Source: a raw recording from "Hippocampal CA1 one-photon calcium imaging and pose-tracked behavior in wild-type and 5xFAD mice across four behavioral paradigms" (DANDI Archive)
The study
The collection covers wild-type and 5xFAD (amyloid model of Alzheimer's disease) mice in open-field and contextual fear tasks, some given saline or the NMDA-receptor blocker MK-801. It was made for asking how CA1 cells represent place, movement, objects and context across days, genotypes and treatments.

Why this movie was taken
It is one of many routine sessions, not chosen for what it shows. Mouse F11, a freely moving 11-month-old 5xFAD male, is back in a chamber first explored two weeks earlier. Seven days before this session it got a footshock there, then MK-801 (0.3 mg/kg i.p.); no shock or injection today. GCaMP6s (CAG promoter) brightens as calcium rises in active neurons, seen by miniscope through a GRIN lens. Left: fluorescence, fixed contrast. Right: the same field as local rise above each pixel's 30th percentile, diffuse background removed, black 0 to white +13.6%; field-wide changes show only on the left. The 59.43 s clip starts 8 s into the session; 178 frames, each averaging 10 raw frames, about 0.34 s apart, so faster changes are blurred. Pixels 2.5 µm. Rigid motion correction; no bleaching correction stated. Behaviour was scored from a separate camera and is not shown.

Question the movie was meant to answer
Which CA1 cells show calcium changes, when and where, while the mouse is back in the chamber?

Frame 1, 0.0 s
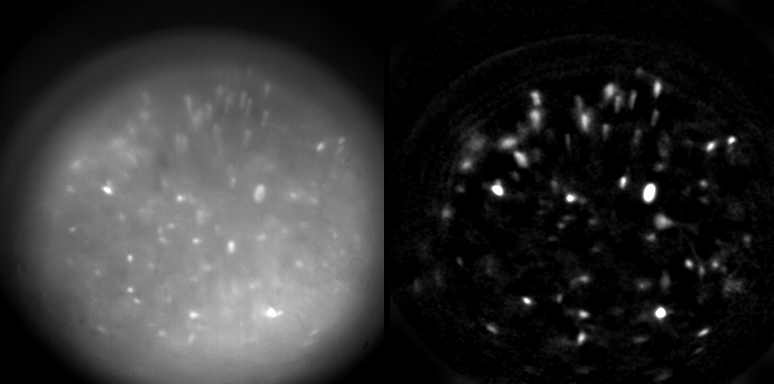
The field is dorsal CA1 of a freely moving mouse, where pyramidal cells combine entorhinal and CA3 input with local inhibition so that small groups fire at particular places or in particular contexts. Spike bursts let calcium into the soma and dendrites, GCaMP6s brightens, and the signal fades over a second or more, outlasting the spikes. CAG is not neuron-specific, so interneurons or glia may also be labelled. The session probes which cells respond when this amyloid-bearing mouse re-enters the chamber where it was shocked a week ago; MK-801 came after the shock, so it may have disturbed consolidation of that memory.

Eight seconds in, activity is already sparse but widespread: dozens of cells stand above their own low-fluorescence level, a few strongly, including a large oval cell right of centre. Several other bodies are bright in raw fluorescence yet nearly dark in the local-rise view, so they are near baseline now; high expression or resting calcium, or autofluorescence, could explain them. Along one margin, active profiles are elongated and roughly parallel, probably obliquely viewed somata and proximal dendrites, although lens-edge distortion could contribute. Because the clip opens mid-activity, onsets are unknown, and no cell can yet be tied to place, fear or freezing.

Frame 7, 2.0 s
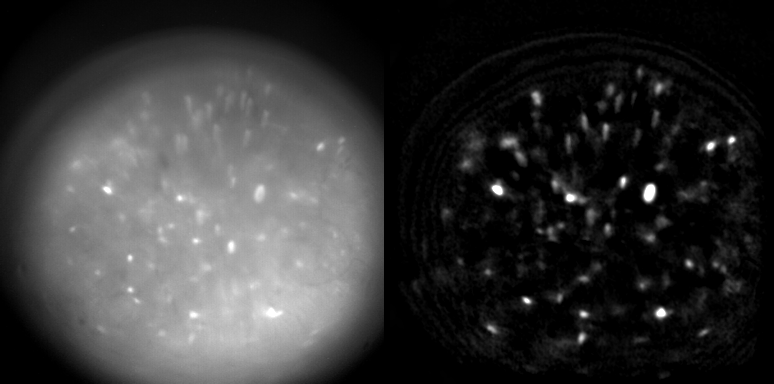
CA1 activity is turning over: calcium is clearing from cells that fired before or near the clip's start while others begin to respond. A roughly triangular soma beside the large oval cell fades over about 1-2 s, a pace that fits GCaMP6s decay and calcium extrusion after a burst. Its thin, winding process is lost by about 1 s, before the soma. Thin neurites clear calcium quickly, though the process may simply have sunk below detection. This shape suggests an interneuron, but does not prove it. Several elongated marginal cells also decay.

Meanwhile, a cell toward the field's centre rises by 0.7 s and stays up, and a small cluster near it strengthens by 2.0 s. A cell to the right peaks near 0.7 s and then fades, a brief response. The oval cell stays at the display ceiling, so its changes are hidden. Raw background also rises, possibly from summed neuropil and out-of-focus activity, though haemodynamics or focus shifts could contribute.

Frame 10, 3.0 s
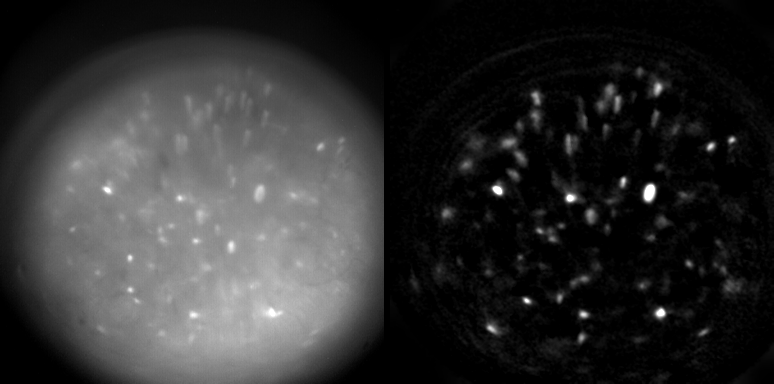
The diffuse calcium-related background falls back over this second, reversing the earlier rise, while individual cells keep changing on their own schedules. The authors' video scoring has the mouse moving until 2.4 s and freezing from then, and the fall starts with that switch. Cell outlines stay sharp as the raw field dims, which argues against a large focus shift. Synchronous neuropil input subsiding as the mouse stops would fit, but blood-volume changes could do the same, and these frames cannot separate them.

Among single cells, a pair near the right edge fades steadily, its calcium probably being cleared after earlier bursts, and part of the small cluster near the centre weakens too. In the marginal group, one elongated cell brightens by 2.4 s, is strongest near 2.7 s and then eases, while several of its parallel neighbours dim. Adjacent CA1 cells are therefore not firing as one block. A weak cell toward the left edge rises by 2.7 s and holds. The large oval cell remains at the display ceiling, consistent with sustained activity or slow clearance.

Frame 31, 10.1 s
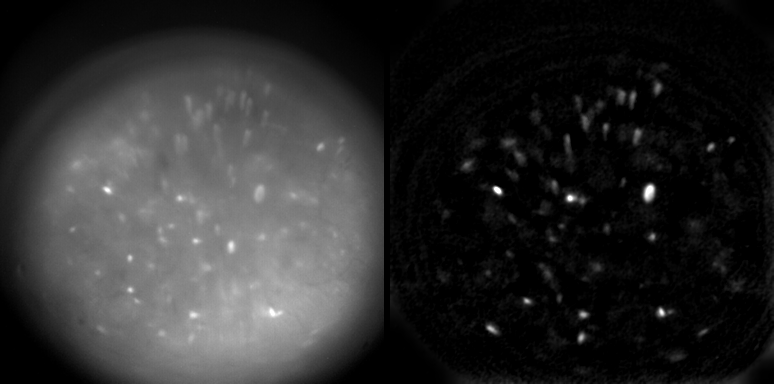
CA1 moves from a brief, broad rise in activity to a quieter state with fewer active cells. The rise builds while the mouse is scored as moving (4.3-5.7 s, within its most active stretch of the clip), and the decline follows as it freezes for most of the time to 10.1 s. Many cells, and the raw background, are brighter around 5.4 s; by 10.1 s both are lower. Movement-related shared input, then reduced drive or stronger inhibition, would fit, although part of the background change could be haemodynamic.

A cell beside the bright leftmost soma shows a thin, straight process at 5.4 s, probably a dendrite filled with calcium by a burst. The process fades by about 8 s while the soma is still up, and the soma is nearly gone by 10.1 s, again consistent with faster clearance in a thin neurite. The cell beside the large oval one and a rounded cell near the centre also fade.

Activity moves within the marginal group: a broad profile strong at 5.4 s gives way to a long, tailed one by 8.7 s. That tailed profile and the cell next to the small bright cell left of centre peak together near 9.1 s, although the background is flat; another marginal neighbour is clearly active at 10.1 s. The right-edge pair rebrightened before dimming, so its earlier fade was not final.

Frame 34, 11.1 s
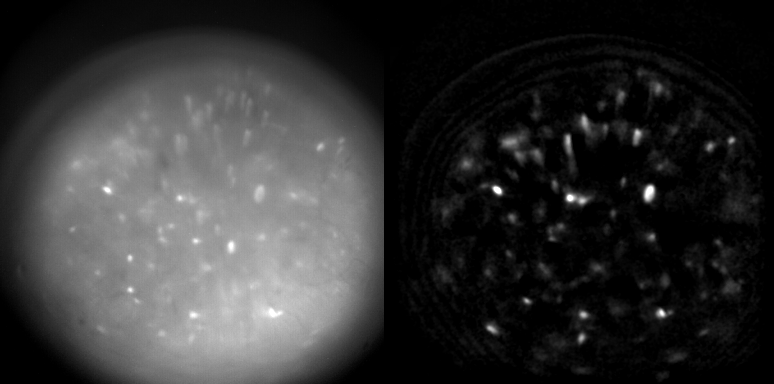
CA1 swings back from its quiet state into another broad rise. The raw background stays low through 10.4 s, then climbs at 10.7 and 11.1 s, while faint, blurred patches emerge across much of the tissue. The rise coincides with a short break in freezing, scored at 10.8-11.1 s, so a wave of movement- or arousal-related input to neuropil and out-of-focus cells would fit, but haemodynamics could contribute. Rings at the lens edge show that background removal is incomplete, so the faintest patches should not be counted as cells.

Clearer responses are selective. A long, tailed marginal cell strengthens steadily, as do the bright small cell left of centre and its adjoining neighbour, and a cluster toward the left margin. A compact marginal cell had begun to climb before the background did; it is strong by 10.7 s and stays up, so its firing probably has its own cause. One of the parallel pair near the margin fades, as do two small cells in the lower field, so calcium is clearing from some cells while others are recruited.

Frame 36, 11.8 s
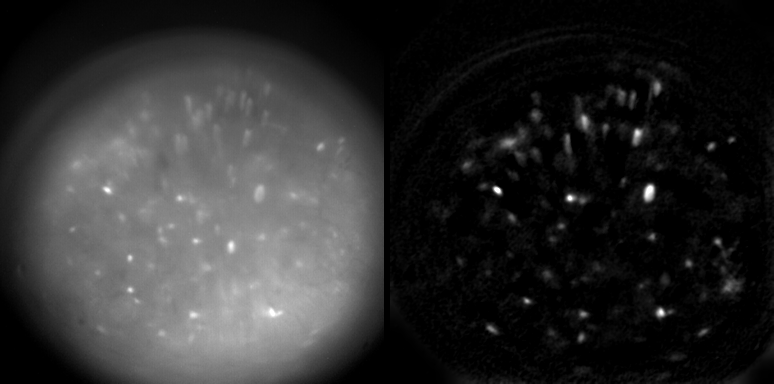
CA1's broad rise ends within about 0.7 s, leaving a sparser set of active cells. The raw background drops and most of the faint, blurred patches vanish by 11.8 s, faster than many somata here have faded. The mouse is scored as freezing again from 11.1 s, so a brief movement-related input could have ended then. Blood-volume change or a small axial movement could also give so short a pulse; sideways displacement is unlikely, because the cells stay in register.

Calcium is also clearing from the long, tailed marginal cell and, more modestly, from the small cell left of centre and its neighbour. Other marginal cells move the opposite way: the compact cell recruited earlier strengthens further, the parallel pair rebrightens by 11.8 s, and a cell beside the pair shows a thin process, clearest at 11.4 s, which may be a dendrite filled briefly with calcium.

Near the right edge, a small body and a patch of fine branches emerge at 11.4 s and strengthen. Calcium entering an interneuron's dendrites or an astrocyte's processes could look like this, but the lens-edge pattern also shifts, so movement could have exposed the branches.

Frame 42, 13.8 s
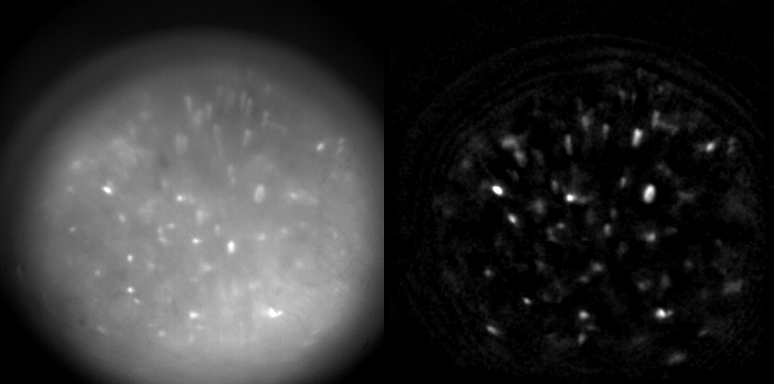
CA1 keeps handing activity from cell to cell. The clearest recruit lies just below the bright leftmost soma: weak until 12.4 s, it rises sharply by 12.8 s, is strongest near 13.4 s and then eases. That fast rise and slower fade fit a short spike burst followed by calcium clearance, and the rise falls within scored freezing (11.1-13.3 s), so movement need not have driven it. Its bright neighbour stays high throughout, so the two do not share the same time course. The compact marginal cell recruited near 10 s holds a high plateau to about 13.4 s, probably through repeated firing.

Near the right edge, the small body and fine branches dim together from about 12.4 s and are nearly lost by 13.1-13.4 s. This graded, shared decline makes one cell's calcium transient more likely than simple exposure by movement. Its roughly 2 s course leans toward a neuron, without excluding an astrocyte.

The parallel marginal pair holds until 13.1 s, then fades. Nearby, a short body with a side arm, perhaps a dendrite, becomes clearer by 13.8 s. Faint patches also reappear as the mouse moves again, but the lens-edge rings change with them, so they may not be activity.

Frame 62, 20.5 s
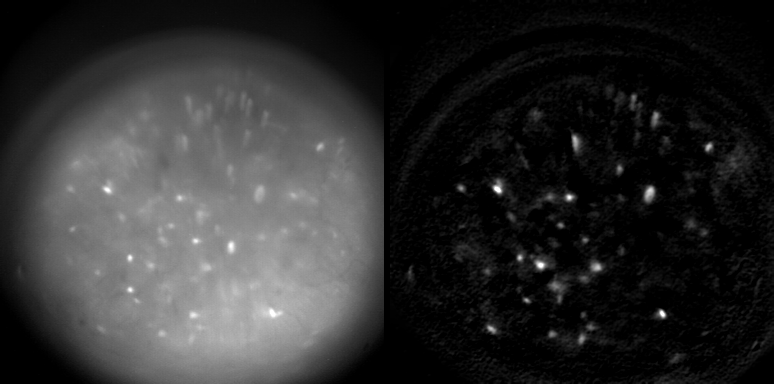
CA1 builds to one of the clip's largest broad rises, near 16.8 s, and then subsides. The background and the number of active cells climb while the mouse is scored as moving (13.3-16.8 s) and fall once it freezes, which suggests movement-related input, though blood volume could add to the background.

Within this wave, immediate neighbours take turns. In the marginal group, one cell is active alone through 14.8 s, its touching neighbour has joined it by 16.1 s, and both stay up to 18.1 s. By 19.5 s the first has faded, leaving the second, so their bursts overlap but start and end separately. A second group, below and left of centre, outlasts the wave: its brightest cell is weak at 13.8 s, rises by 14.8-16.1 s and remains high at 20.5 s, with a smaller neighbour joining by 17.1 s. Continued firing is likely, since this outlasts ordinary GCaMP6s decay. A small cell near the centre fires abruptly at 17.8 s, during freezing, then decays.

A long, faint process links the marginal group to the small bright cell at 14.8 s, looks branched at 16.1 s and is gone by 19.5 s. Calcium in overlapping dendrites is plausible, but the changing shape leaves vessel movement possible. The cell below the leftmost soma clears by 16.1 s, completing its transient.

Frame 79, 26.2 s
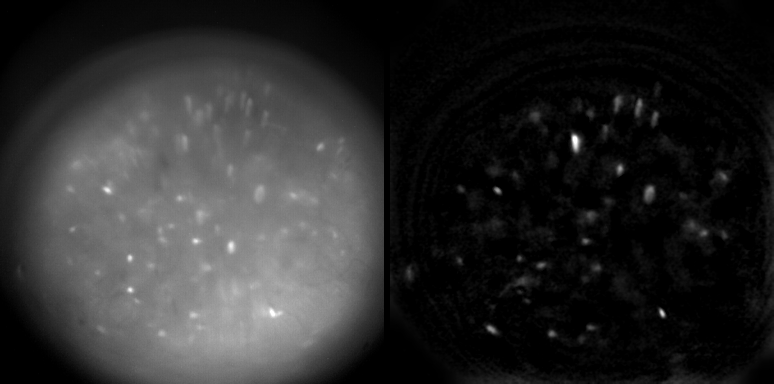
CA1 moves into a sparser state as the mouse, scored as freezing from 22.0 s, stays still, and the group below and left of centre, which had held its activity, lets go. Its brightest cell stays high to about 23.5 s, then fades with its neighbours and is weak by 25.2-26.2 s. The leftmost soma also loses much of its signal, and the raw background falls. Reduced drive during immobility or stronger inhibition could explain this, although haemodynamics may contribute. Simple signal loss is unlikely to be the whole cause, because the broad, tailed marginal cell stays bright and even strengthens, probably through continued firing.

Other cells respond briefly within this decline. The small central cell that fired at 17.8 s fires again, peaks at 21.5 s and is faint by 23.5 s, fitting a short burst; a broader cell nearby peaks around 24.2 s. Marginal neighbours again take turns: one is strongest at 22.5 s, another at 24.2 s. The large oval cell slowly dims but remains above baseline, suggesting waning activity with gradual calcium clearance.

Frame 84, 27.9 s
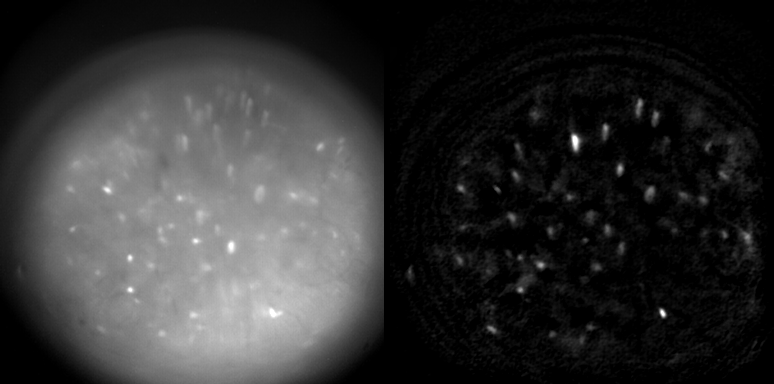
CA1 begins another broad rise as the mouse briefly breaks off freezing, while most of its strongest cells keep their own time courses. The raw background changes little until about 27.2 s, then brightens by 27.9 s; movement is scored from 27.4 to 28.1 s. Small responses appear at several scattered cells near the centre and left of it, but some are bodies that were already bright in raw fluorescence. Shared, movement-related input could recruit them, but blood-volume change could also scale up bright bodies and background together.

Selective changes are more secure. In the marginal group, one elongated cell fades to near baseline by 27.5 s, while another, beside the broad, tailed cell, strengthens; the tailed cell itself stays very bright, probably through continued firing. The leftmost soma continues clearing calcium.

Fine, branch-like signal emerges near the right edge at 27.9 s, resembling the patch at 11.4 s. Its recurrence with a broad rise and a bout of movement revives local tissue or vascular movement as an explanation, alongside calcium in processes.

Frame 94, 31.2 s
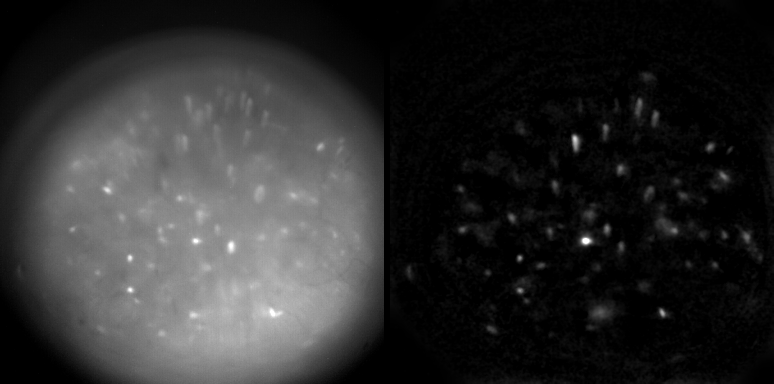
One CA1 cell near the centre, just left of the midline, fires strongly as the broad rise subsides. It is barely above baseline at 28.5 s, reaches the display ceiling by 28.9 s and is still very bright at 31.2 s, so an intense burst, probably with continued firing, fits. The burst starts within a scored freezing bout (28.1-29.6 s), so movement did not immediately trigger it. A faint, uneven glow beside it, toward the marginal group, lasts until about 30.6 s and could be dendritic calcium or scattered light. An adjacent pair on that side strengthens from 28.5 to 29.9 s, then fades, suggesting partly shared input.

A soft patch in the lower field builds from 28.9 s, probably from an active cell below focus. The broad, tailed marginal cell eases slightly.

Several unrelated cells, including two near the centre and one of the parallel marginal pair, dip together around 29-29.5 s and recover by 30.2 s. The raw background does the same, and the recovery coincides with a short movement scored at 29.6-30.2 s. The field does not visibly defocus, so a shared fall in drive during freezing, or a haemodynamic change, fits better than a focal shift. The right-edge branches are sharpest at 28.9 s, before the bottom of that dip; a calcium transient and local tissue movement both remain possible.

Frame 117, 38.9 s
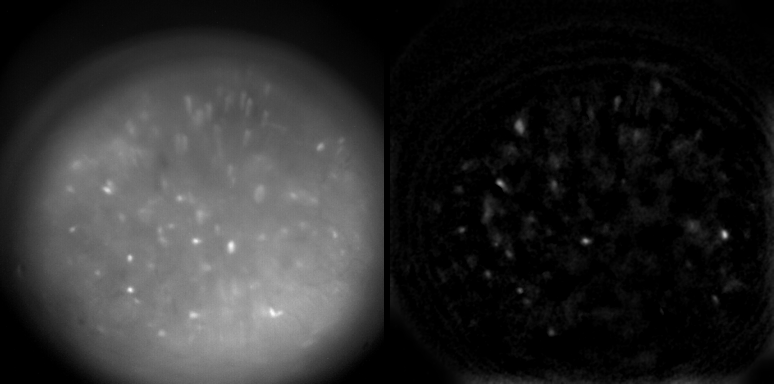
CA1 shifts to a different, sparser set of active cells as several long-running responses end. The broad, tailed marginal cell stays strong to 32.6 s, then fades and is nearly gone by 38.9 s. The large oval cell reaches near baseline by 33.9 s. The intense central cell falls sharply between 32.6 and 33.9 s but keeps a moderate signal, which suggests weaker continued firing after its burst.

As these cells clear calcium, a small body near the right edge strengthens from 33.9 s and is still bright at 38.9 s. A cell just above the central one responds briefly around 36.3 s. A body touching the leftmost soma brightens abruptly at 37.6 s, while the soma itself stays near baseline; a broader cell between it and the marginal group rises with it and is still bright at 38.9 s. The mouse is scored as freezing throughout 30.2-38.9 s, so changing place is an unlikely cause of this turnover; internally generated activity or drifting input fits better. Elsewhere, synchronous CA1 ensembles form during immobility as well as locomotion (PMC12517686).

The right-edge branched structure waxes and wanes, and the lens-edge rings change too, so local movement remains a plausible contributor. A curved band below the leftmost soma appears at 37.6 s with the touching body, so it could be part of an active cell rather than a vessel.

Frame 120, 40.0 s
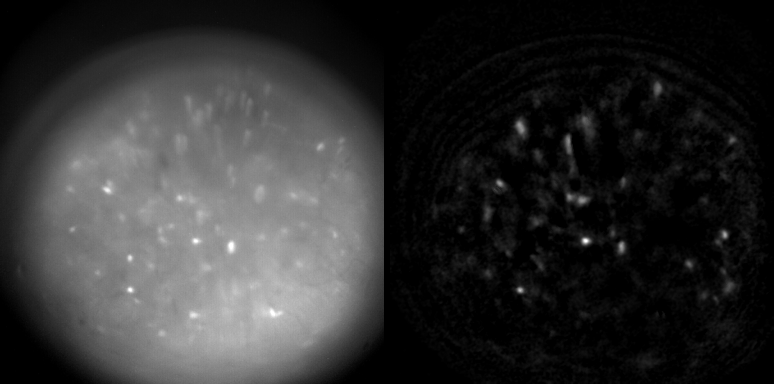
CA1 begins another broad rise just as a nine-second freezing bout ends, and the recruitment is centred on the middle of the field and the nearby marginal group. The raw background dips at 39.3 s, then brightens by 39.6 s; movement is scored from 39.5 s, so input linked to movement or arousal fits. At that moment the moderately active central cell rises sharply, and it stays high at 40.0 s, fitting a renewed burst. A long, narrow profile in the marginal group appears with it and strengthens, while a small cluster below its tip becomes clear by 40.0 s. The profile points toward this cluster, so it could be a dendrite filling with calcium alongside its soma, although no continuous link is visible.

Two bodies that are always bright in raw fluorescence, one beside the central cell and one below and left of it, also rise. Blood-volume change could scale these up with the background, so their responses are less secure. The small right-edge body instead fades, probably clearing calcium, which argues against a purely field-wide brightening.

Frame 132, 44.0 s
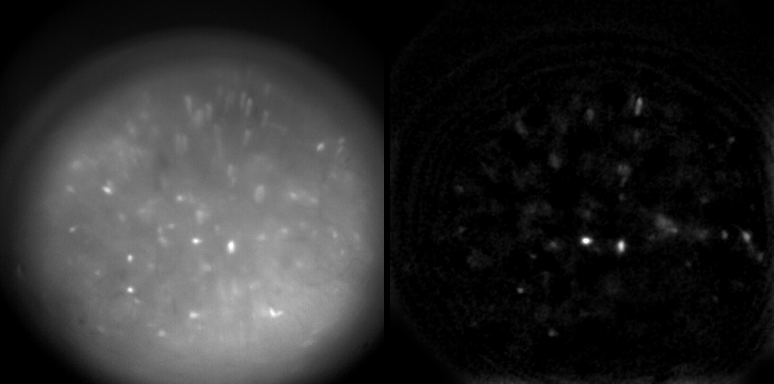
The broad rise peaks near 41.3 s, when the leftmost soma and the central cell burst together and a branched network appears between them. The network rises and falls with the leftmost soma, which jumps at 41.0 s and is largely spent by 43 s; the branches fade by 42.0 s and are essentially lost by 42.6 s. The central soma stays bright to 44.0 s without them. Calcium therefore probably filled the leftmost soma's dendrites and cleared first from these thin compartments, although nearby neuropil and the raised background may contribute. Freezing resumes at 41.2 s, and the background then falls.

An elongated cell below the leftmost soma fires briefly at 40.6-41.0 s with the body touching that soma, just before the network peaks; this is not the cell that fired near 13 s. The narrow marginal profile and the cluster at its tip fade together by 42.6 s, consistent with one cell or shared input. One of the parallel marginal pair then takes over, strongest around 43 s.

The bright body beside the central cell looks stronger, but its contrast with nearby tissue changes only slightly, so its activity remains unproven. A diffuse streak toward the right edge emerges by 43.3 s with the branches there, so local movement remains plausible.

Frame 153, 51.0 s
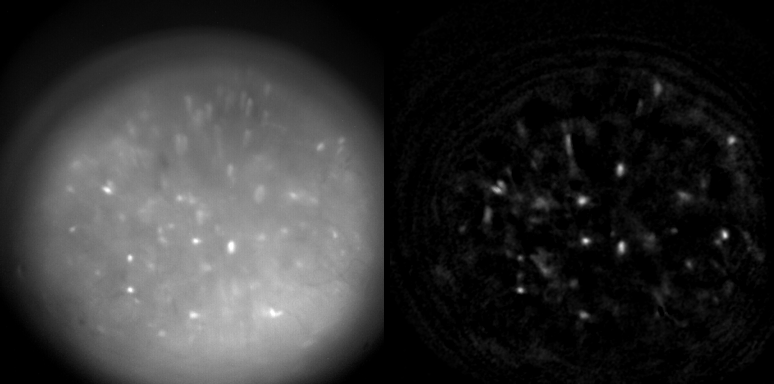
CA1 goes from a sparse state dominated by two strong responders to two broad rises that recruit a different set. A cell between the marginal group and the bright midline body is weak at 45.0 s, strong by 46.3 s and strongest near 48.4-48.7 s. The small right-edge body stays bright from 45.0 to 48.7 s, so both probably fire repeatedly before easing, during a freezing bout that lasts to 48.5 s.

The raw background then brightens by 48.7-49.4 s, as the mouse is scored as moving, dips, and brightens again at 51.0 s as it breaks freezing once more. In the marginal group, one elongated cell fades as its outer neighbour takes over. A long, narrow profile emerges by 48.7 s, and one cell of the cluster below its tip is strong by 51.0 s; this is probably the pairing from 40.0 s, though the small bright cell stays silent. An elongated cell below the leftmost soma and the body touching that soma fire together near 49.0 s. The leftmost soma itself fires at 50.0 s, and a fan of fine signal spreads from it toward the centre, strongest at 50.7 s and fading by 51.0 s, probably calcium in its dendrites.

The central cell and the bright body beside it dip together at 45.0 and 47.7 s, when the background is low, and recover together, so the body may only be scaling with the background. A wavy process at lower right could be a neurite or a shifted vessel edge.

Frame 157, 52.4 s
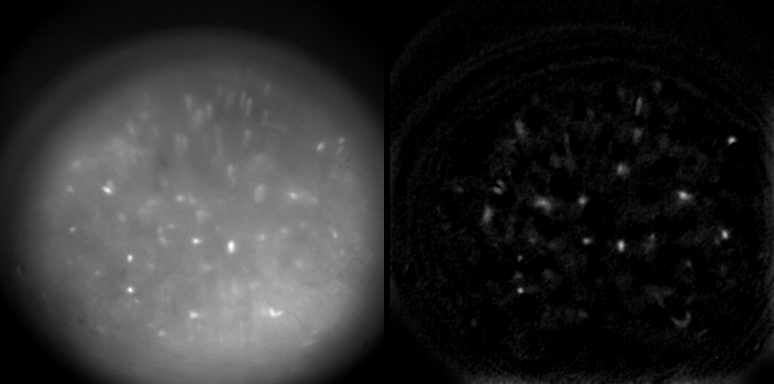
The broad rise subsides as the mouse freezes again from 51.4 s, yet CA1 keeps recruiting selected cells. The raw background falls steadily to 52.4 s, and the right-edge branches fade with it. The narrow marginal profile weakens from 51.7 s and is barely visible by 52.4 s. The cell below its tip stays bright to 51.7 s and then dims, so calcium may be clearing first from a dendrite and then from its soma, although the link remains unproven.

A soma to the side of the large oval cell, about 80 µm from the triangular one that faded early in the clip, strengthens from about 51 s and is still rising at 52.4 s. Its rise against a falling background makes renewed firing likely. A body where the fan from the leftmost soma spread at 50.7 s is now distinct and strengthening too. In the marginal group, an outer cell fades as its slender neighbour becomes clearer. The left-margin cells peak around 51.4–51.7 s, then clear calcium.

The wavy lower-right process gives way to a curved hook; this change of shape favours a shifted vessel or tissue edge over a calcium-filled neurite.

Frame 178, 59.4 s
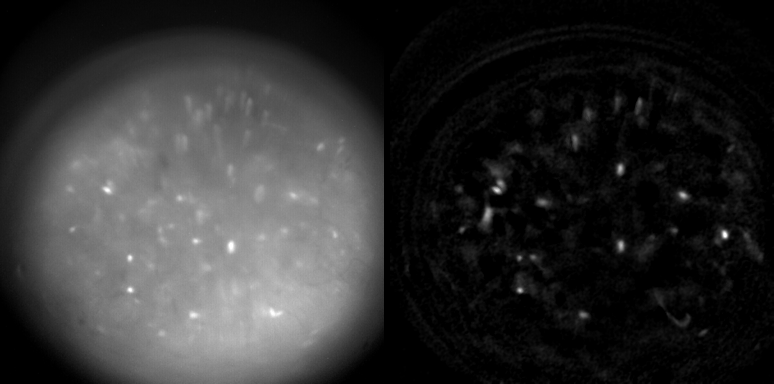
The leftmost soma fires the clip's clearest late burst, probably strong enough to carry calcium into its dendrites. It is near baseline at 55.7 s and at the display ceiling by 57.1 s, when a feathery network fans from it toward the field's centre. By 58.4 s the network is nearly gone but the soma is still bright, the same thin-neurite-first clearance seen before. The central cell shows no burst at all, while this soma also fired with the networks at 41.3 and 50.7 s, so all three probably belong to it; neighbouring neuropil may contribute. The mouse is scored as freezing throughout 51.4-59.4 s, so movement did not trigger this burst. In trace fear conditioning, some CA1 neurons raise their activity during a period of strong freezing (PMC6608968), but one cell's burst cannot show such a link.

Elsewhere, handover continues. A tailed marginal cell switches on abruptly at 53.1 s and fades over some 3 s, and the broad, tailed cell responds again near 58.4 s. The cell between the marginal group and the midline body strengthens by 54.7 s and stays active, probably through repeated firing, while the small right-edge body strengthens again.

At 59.4 s the elongated cell below the leftmost soma is active again together with the body touching that soma. The two have risen together repeatedly, which makes one cell or shared input likelier than a field shift, and explains why the soma looks doubled.

